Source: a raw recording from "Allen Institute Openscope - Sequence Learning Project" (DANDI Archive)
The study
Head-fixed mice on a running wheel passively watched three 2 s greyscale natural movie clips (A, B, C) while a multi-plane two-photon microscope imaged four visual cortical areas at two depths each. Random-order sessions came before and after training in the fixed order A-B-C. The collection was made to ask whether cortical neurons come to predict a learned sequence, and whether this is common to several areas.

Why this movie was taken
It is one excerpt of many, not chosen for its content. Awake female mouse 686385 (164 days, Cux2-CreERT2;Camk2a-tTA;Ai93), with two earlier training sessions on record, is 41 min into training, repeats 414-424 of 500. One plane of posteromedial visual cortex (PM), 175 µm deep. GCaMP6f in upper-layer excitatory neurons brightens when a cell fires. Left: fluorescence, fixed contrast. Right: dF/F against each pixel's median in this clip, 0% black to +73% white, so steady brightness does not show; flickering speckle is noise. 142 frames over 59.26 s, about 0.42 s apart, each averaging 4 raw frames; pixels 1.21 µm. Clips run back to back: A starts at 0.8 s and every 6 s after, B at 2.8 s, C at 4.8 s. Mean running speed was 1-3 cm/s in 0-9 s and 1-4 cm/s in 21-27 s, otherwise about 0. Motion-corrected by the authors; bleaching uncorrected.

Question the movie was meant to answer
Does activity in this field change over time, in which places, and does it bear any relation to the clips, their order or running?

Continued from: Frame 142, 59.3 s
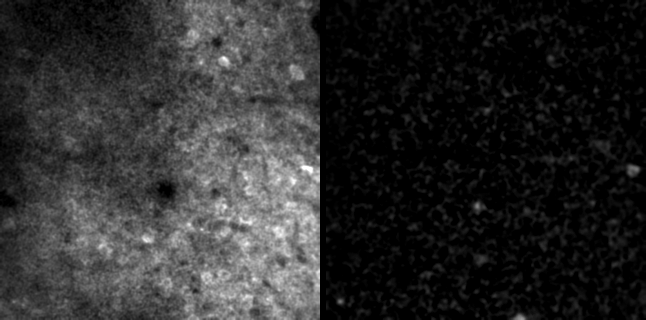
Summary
Layer 2/3 neurons in PM fire sparsely, and GCaMP6f shows a small active set changing within each 6 s cycle. A late-C neuron, already bright at 0.0 s, was active in all ten C presentations that reached their second half, and fell around the switch to A. An upper-right neuron then fired early in all ten A presentations (for example 7.1, 18.9, 31.1, 37.0, 49.2, 55.1 s), followed by a soma left of the vessel and often by a lower-left neuron (26.5, 38.2, 44.6, 50.4 s). Early B was usually nearly silent. Late-B and early-C cells were less dependable: the touching pair fired at 4.6-5.5, 16.8 (weakly), 22.7-23.1 and, one member only, 29.4 s, then largely dropped out. An upper-field soma burst 0.9 s into B in three cycles (9.7, 27.7, 51.7 s). Beneath these cells the neuropil glow changed by a few percent, lowest from mid-A to early B and rising late in B.

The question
Largely answered. Activity changes over time, most strongly in scattered single somata, but weakly across the whole field too; the neuropil's link to clip phase is stronger than expected by chance (p < 0.001, shuffling each cycle's timing). Several somata follow clip phase. Walking is not required, since strong responses occurred at rest. It may raise gain: the late-C soma peaked at about +150 to +170% in the three walking cycles and +62 to +137% in the seven at rest. In other work, running tends to lower average PM activity during stimuli, with single cells differing in sign [PMC8967903]. This movie alone cannot settle order, because A always followed C. A random-order recording of the same field four days later helps: at the matching places, the upper-right cell responded to all five A presentations (two weakly), whether B, C or grey came before, and to no other clip. The late-C cell responded in three of five complete Cs, after B or grey. Images are therefore enough to drive these cells, although learned order could still adjust response size.

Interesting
1. Clip A's cells fire in a staggered order (37.0, 37.4-37.8, 38.2 s; similar at 49.2-50.4 s). They may prefer successive images, or local circuits may generate the timing. I am confident of the order, not its cause. Shuffling frames within A, or inserting a pause, would separate these.

2. Reliability and gain differ among cells. The late-C soma never failed here but was larger during walking, whereas one member of the touching pair gave its strongest response at rest (29.4 s) and then nearly vanished. Arousal may scale some cells while others drift for other reasons; three walking cycles are few. Pupil size and running could be regressed against all 500 repeats.

3. The strongest responders are almost invisible between bursts (late-C soma at 59.3 s), while several resting-bright, ring-like cells change little. The bright cells may have more sensor, higher resting calcium or different tuning. The contrast is clear, its meaning uncertain. Compare tuning with baseline brightness, using a calcium-insensitive co-label to estimate expression.

